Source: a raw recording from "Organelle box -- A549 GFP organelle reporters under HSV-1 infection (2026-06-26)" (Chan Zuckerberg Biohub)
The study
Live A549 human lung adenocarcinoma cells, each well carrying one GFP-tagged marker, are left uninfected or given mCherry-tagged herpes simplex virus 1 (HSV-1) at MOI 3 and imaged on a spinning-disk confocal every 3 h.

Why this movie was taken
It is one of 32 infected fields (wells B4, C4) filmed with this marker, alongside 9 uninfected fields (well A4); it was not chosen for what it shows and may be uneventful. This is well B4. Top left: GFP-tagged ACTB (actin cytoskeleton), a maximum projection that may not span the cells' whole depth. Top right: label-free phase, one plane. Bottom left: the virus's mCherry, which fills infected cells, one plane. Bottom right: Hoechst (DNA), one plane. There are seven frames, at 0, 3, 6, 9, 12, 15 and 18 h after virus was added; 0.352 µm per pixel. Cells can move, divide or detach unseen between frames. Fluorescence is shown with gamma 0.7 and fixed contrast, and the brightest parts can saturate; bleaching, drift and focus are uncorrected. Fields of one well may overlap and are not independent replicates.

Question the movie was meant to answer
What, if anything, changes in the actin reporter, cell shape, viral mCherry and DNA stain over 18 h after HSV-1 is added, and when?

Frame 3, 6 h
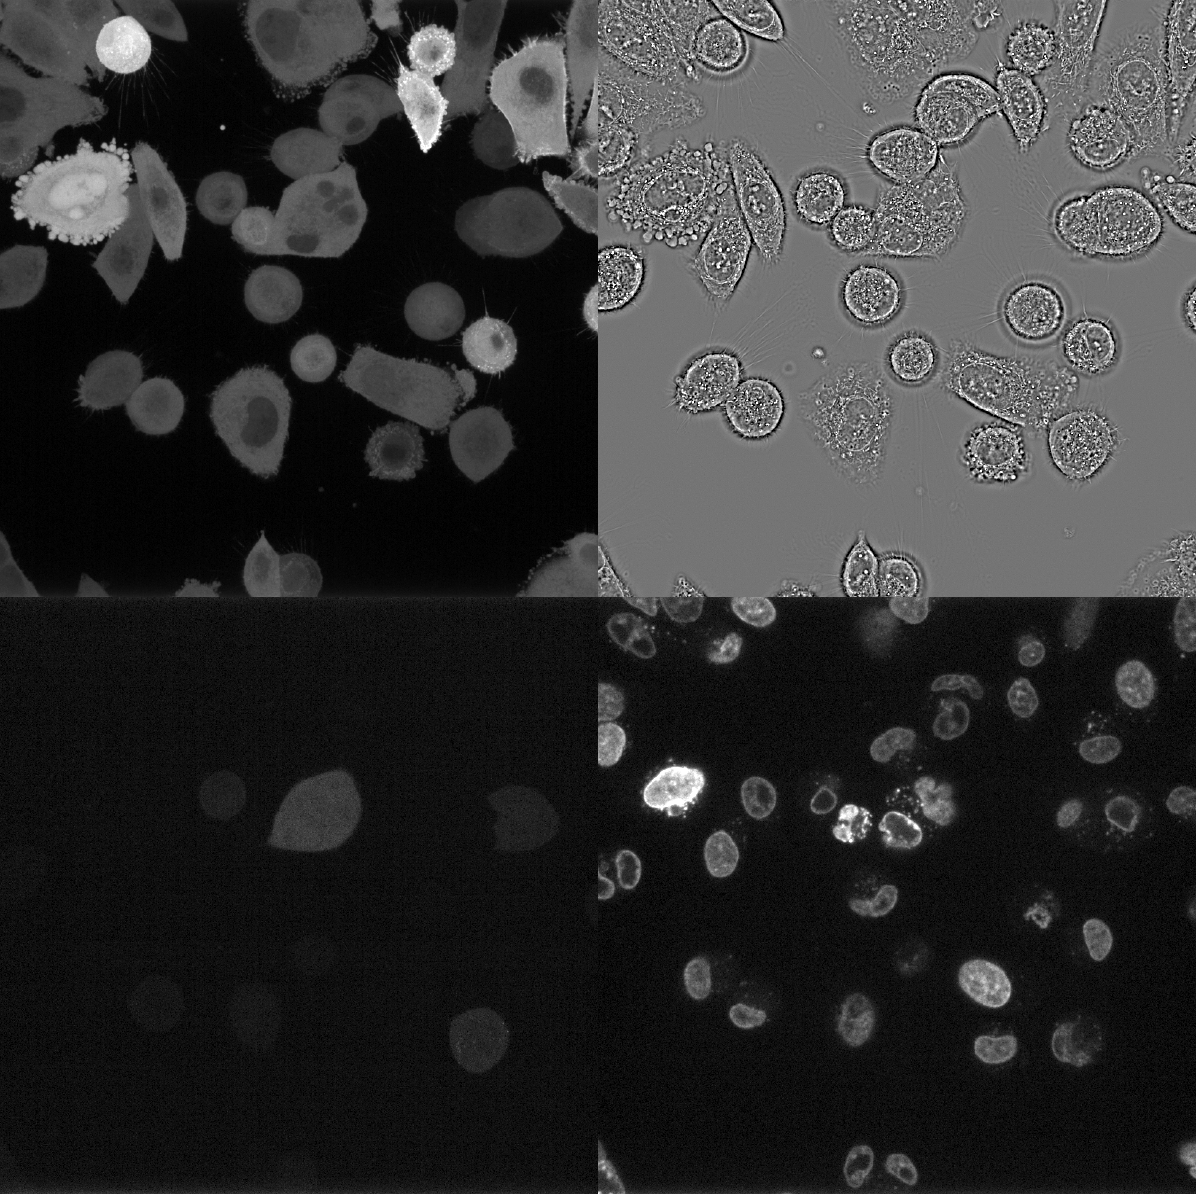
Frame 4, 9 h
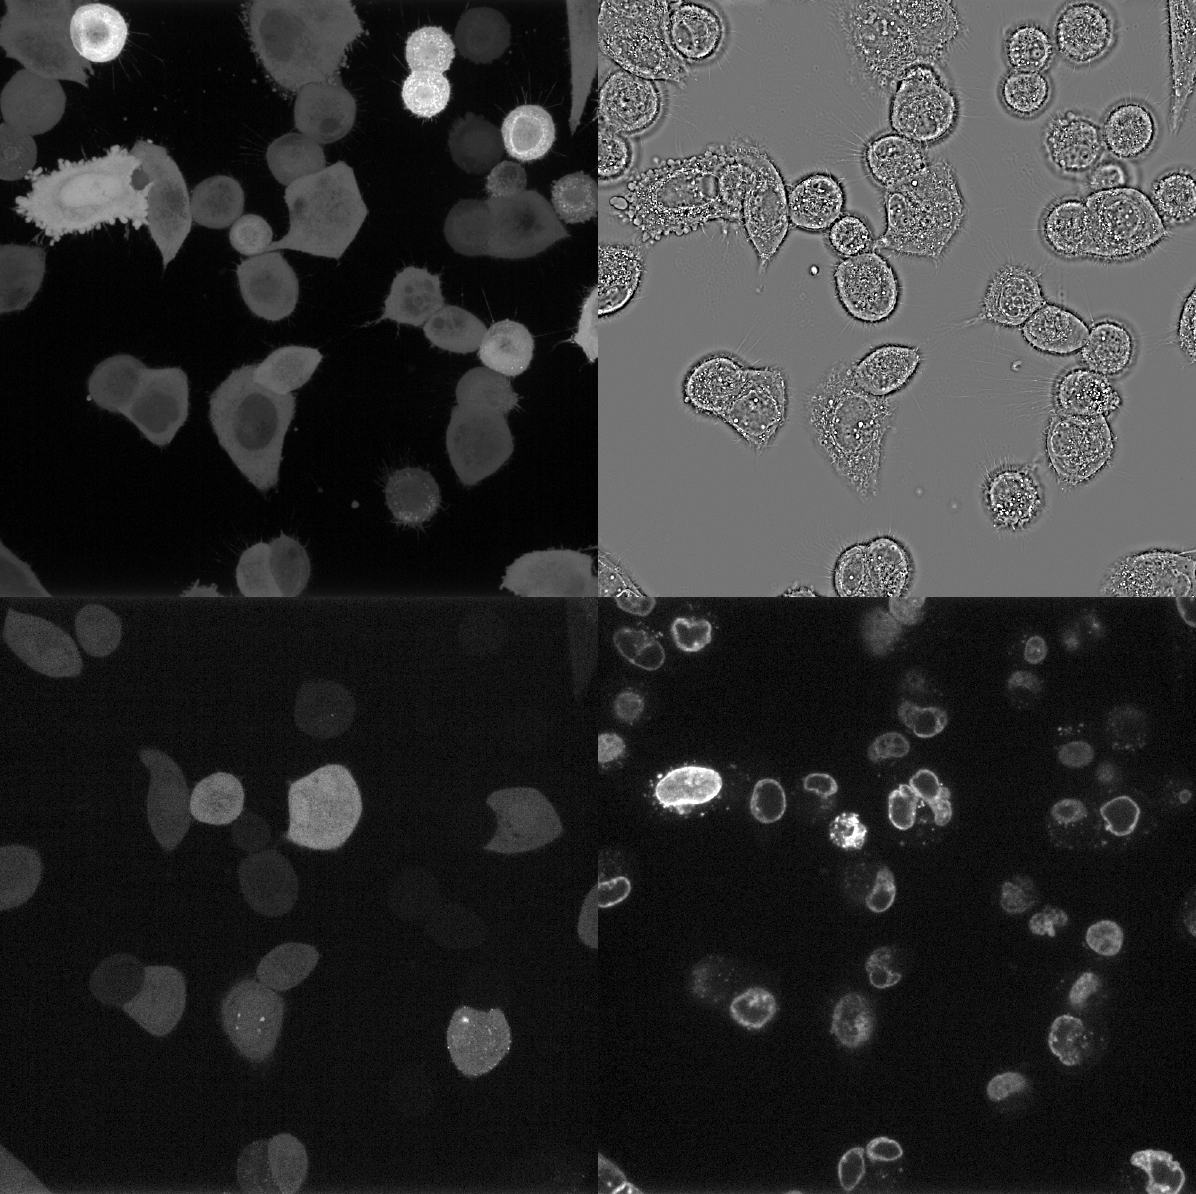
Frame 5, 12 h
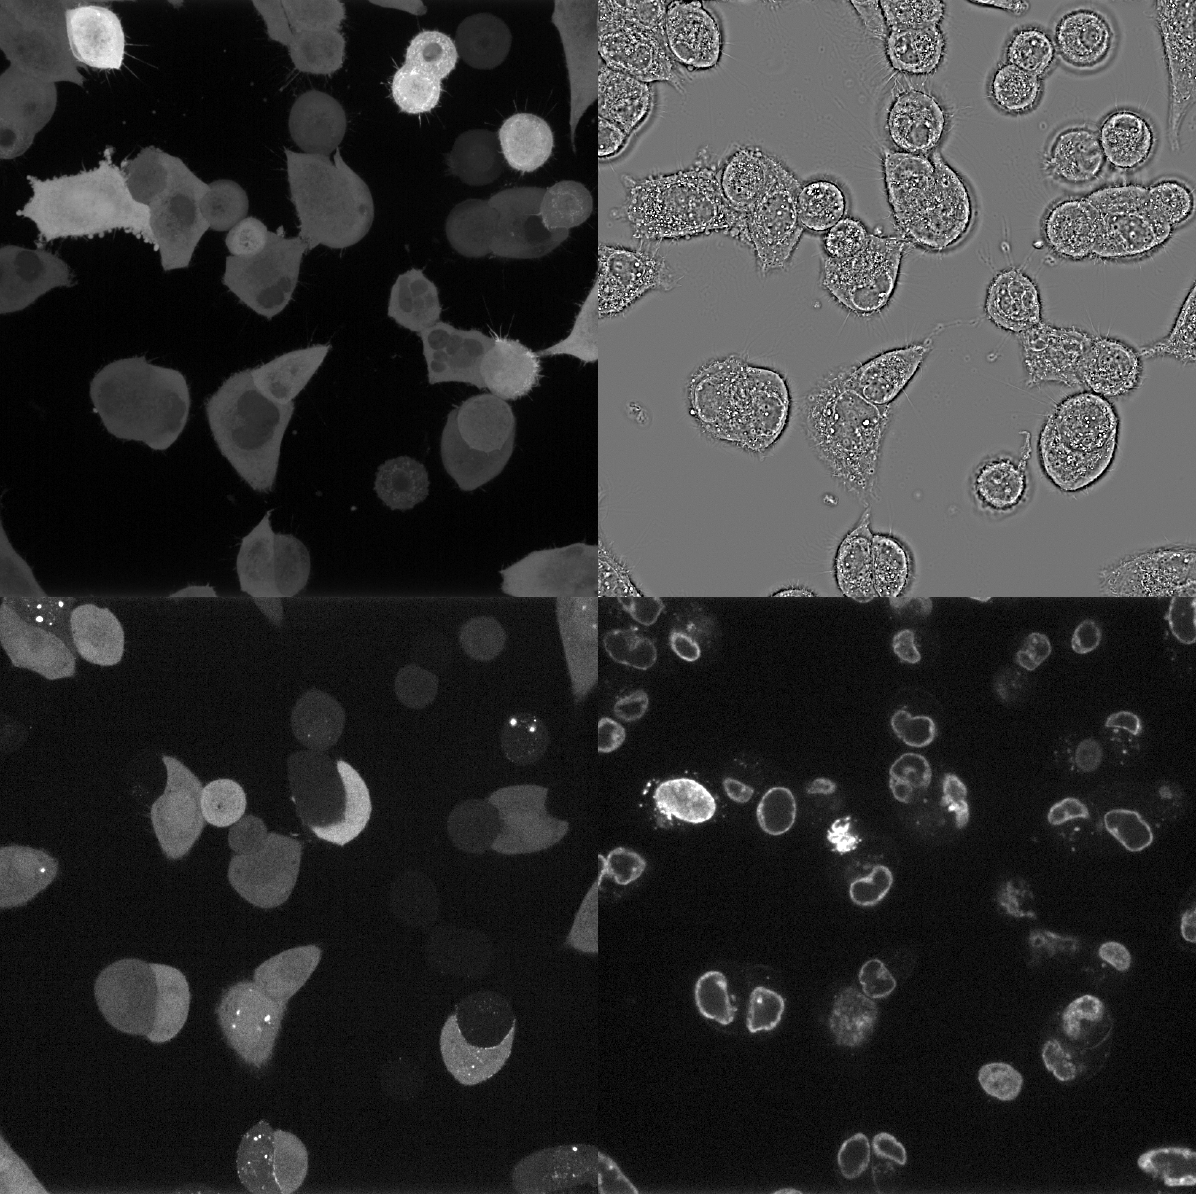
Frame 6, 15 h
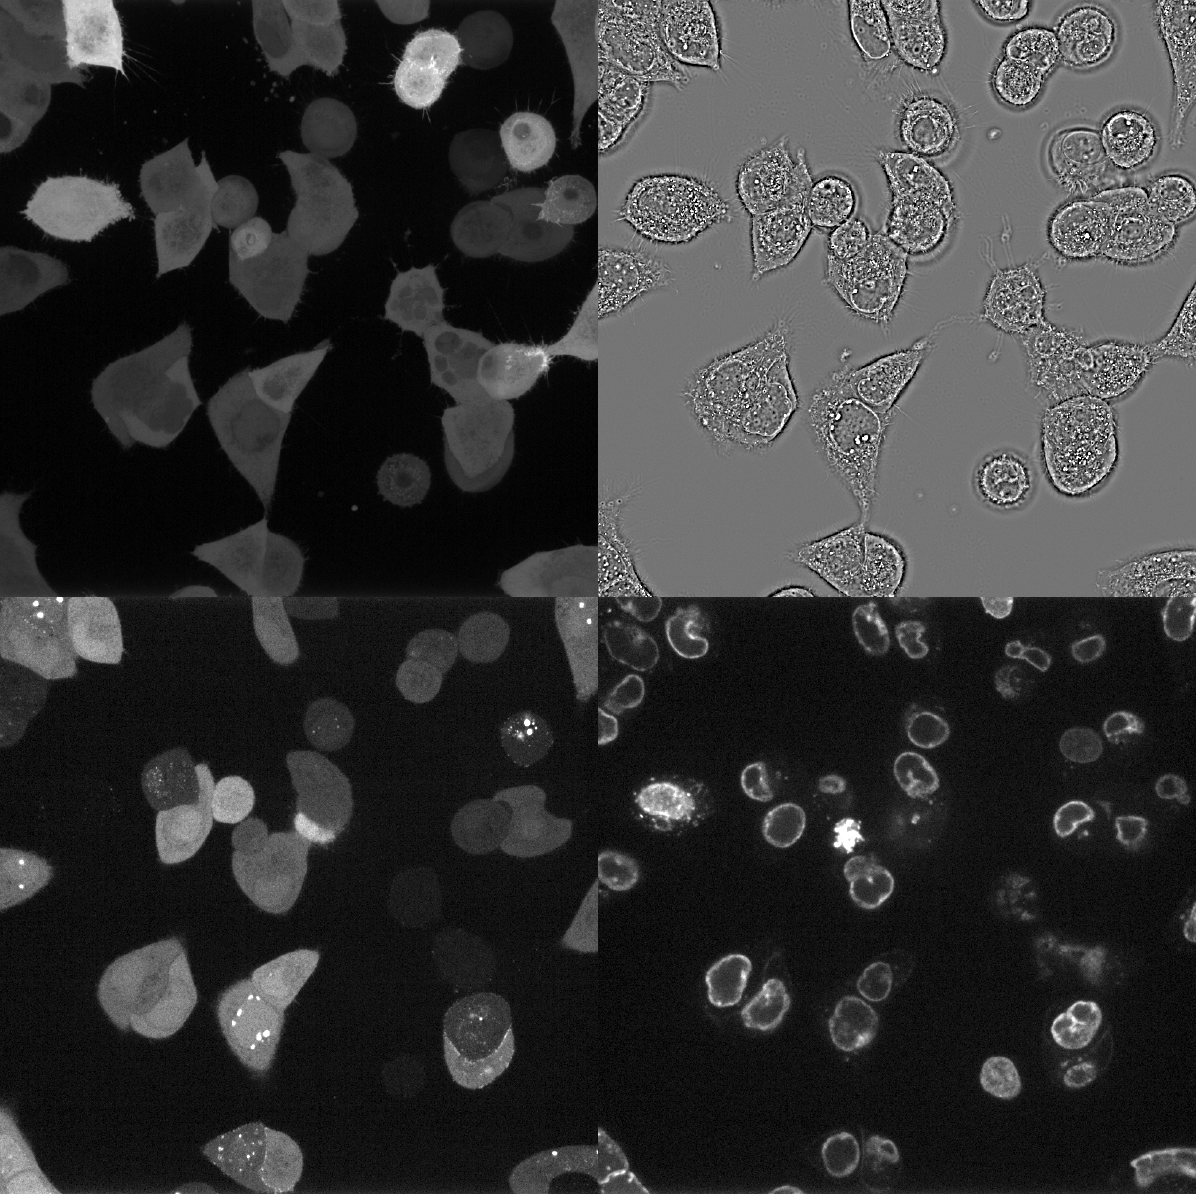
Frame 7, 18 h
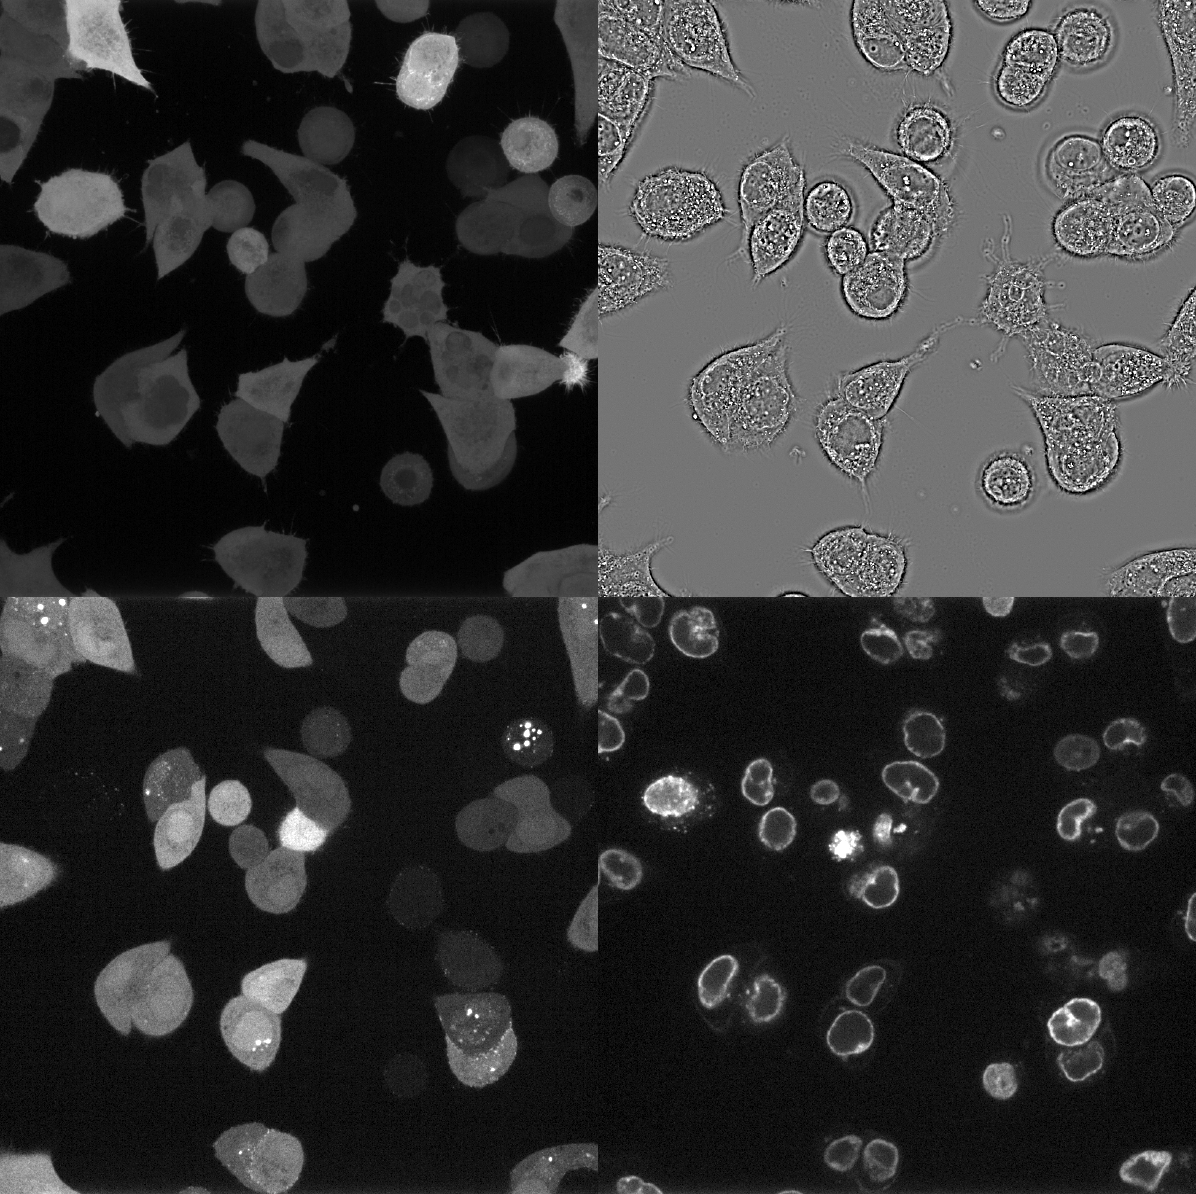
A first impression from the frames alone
Infected cells regain adhesion while viral expression rises. Seen: cells round or contract by 6 h, then from 9 h many mCherry-positive cells become angular, pointed or polygonal, with mCherry still rising and Hoechst-rimmed nuclei appearing. Established: HSV-1 cytopathic effect is usually described as progressive rounding. Inference: two opposing phases may exist, an early adhesion loss and a later re-adhesion in cells with hollow nuclei, perhaps driven by different viral or host programmes.

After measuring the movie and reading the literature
Some rounded herpes-infected cells spread out again
Of 28 hand-picked lung cells that had rounded up six hours after herpes virus was added, 13 later looked spread or pointed and stayed so, 2 spread and rounded again, 7 stayed round and 6 could not be judged; the cause is unknown.

What is missing comes first: there is no mock-inoculum control, adhesion or tension marker, volume measurement, blind scoring or perturbation. Cause is therefore untested.

Herpes simplex rounding is usually described as progressive. The first reader saw cells round by 6 h, then turn angular, and proposed lost and regained adhesion. Of 28 rounded cells picked by hand at 6 h in four infected movies, 13 re-spread and stayed so, 2 did so and rounded again, 7 stayed round, and 6 could not be scored. Dropping four cells that are cut by the edge, overlapped or possibly fused leaves 9 of 24. Of 11 cells that could be outlined, 6 kept a larger footprint, 2 gained it briefly and 3 did not.

The cleanest case is the isolated lower-left pair: joint footprint 743 to 1121 µm² from 6 to 15 h while displayed mCherry rises from 17 to 95, with three thresholds agreeing. A ball without mCherry in B_4_2 stays at 231 to 250 µm², so the measurement can return no change.

Evidence against a general recovery: main-field GFP coverage falls from 0.69 to 0.37 and stays there. The link to viral expression is loose: one weakly mCherry-positive ball turns spiky, one strongly positive ball stays round. Rimmed nuclei already exist at 6 h, so they do not mark a second phase.

Could the processing produce it? GFP is a maximum projection that may not span the full depth. If a ball's widest part lay outside it at 6 h, later flattening would exaggerate the area gain. Phase shows the same shape changes by eye, but its footprint was not measured. A projection artefact would not readily create corners and tips. Dimming works against a false gain at fixed threshold, gamma is constant, and only seven frames at 3 h spacing leave identities probable rather than certain.

Re-spreading balls occur in all three other infected movies, weakly in C_4_9. Neither uninfected movie shows collective rounding.

I favour partial reversal of an early contraction in some cells. Fusion truly enlarges others: in B_4_2 a bright cell becomes a four-nucleus body. Recovery from handling, and swelling, remain open. Mitosis is unlikely.

The nearest opened papers are PMC5215335, where pUL7-pUL51 stabilises focal adhesions, PMC13431605, with F-actin up then down, and PMC6249643, where vaccinia but not HSV-1 cells show volume recovery. What is left as new is the tracked rounding and partial re-spreading in a subset of HSV-1-exposed A549 cells. Ten open searches finding none is weak evidence.

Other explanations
1. Cell fusion and overlap enlarging outlines. Real for some cells (about 20% as main cause): in B_4_2 a bright cell becomes a four-nucleus body as an adjacent ball disappears; C_4_9 has large multinucleated cells; 4 of the 13 counted cells are edge, overlap or possible fusion cases. Against as a full account: cells 12 and 20 enlarge with corners and no visible merger.
2. Early disturbance by inoculum or medium, then ordinary recovery (15-20%). Cannot be excluded: mock handling is not described. Controls spread throughout.
3. Late swelling rather than spreading (about 10%). Volume not measured. Corners and tips argue for spreading but do not exclude swelling as well.
4. Crowding deforming balls. Contributes to crescents (cell 11); corners facing empty space in cells 12, 20 and the pair argue against it alone (below 10%).
5. Projection depth, focus or display (about 5%). See full report.
6. Mitotic rounding (below 5%): visible nuclei in picked balls are interphase-like, rimmed or out of focus, no clear metaphase plate; out-of-focus nuclei cannot be judged.
7. Selective detachment: can affect field coverage, not the tracked gains.
The rivals can act together, so these figures are judgements and need not sum to one.

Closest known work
Nearest for HSV-1: PMC5215335 (passages read): pUL7-pUL51 localises to focal adhesions, stabilises them and slows rounding; deletion viruses round cells faster. Same: viral proteins help keep infected cells attached. Differs: fixed cells, maintenance, not recovery after rounding.
PMC13431605 (passages read): F-actin +47% at 6 h and -46% at 12 h versus mock. Same: two phases, similar timing. Differs: F-actin amount, other cells and doses; no re-spreading in the passages read.
PMC6249643 (passages read): nearest in form. Vaccinia-infected cells shrink and recover volume; HSV-1 effects from 8-10 h, roughening at 16 h, no volume oscillation (this speaks mildly against a general HSV-1 recovery, though it measured HeLa volume, not footprint); rhinovirus gives a transient branched shape.
PMC10317221 (passages read): HSV-1 effect in fibroblasts is rounding at 20 h, no reversal described; this fits one-way rounding.
PMC9262197 (passages read): organelle and microtubule remodelling, no shape recovery.
PMC5425256 (not opened, abstract): vaccinia F11 drives RhoC-ROCK contraction.
Left as new: only the tracked sequence of rounding then partial re-spreading in some HSV-1-exposed A549 cells.

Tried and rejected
Automatic selection of isolated round components found 5 objects, one of them a fragmenting, apparently dying cell; circle detection found 6 before a plotting error. Both were too strict, so 28 were picked by hand, with selection bias and no blinding. Connected-component tracking failed for touching cells; only the pair and cells 12 and 16 were kept from it. Seeded watershed failed for cell 7 at 12 and 15 h and cell 11 from 12 h, and partly for cell 2 at 15 and 18 h and cell 3 at 12 h; failed values are not used. Perimeter-to-area by field was uninformative because cells merge. A strict link between mCherry and re-spreading was rejected on cells 3 and 7. Literature searches covered open papers only; early rounding then recovery in cytomegalovirus is recalled from memory, was searched once and not found. Not run: phase-based footprint, mock comparison, blind scoring, volume.

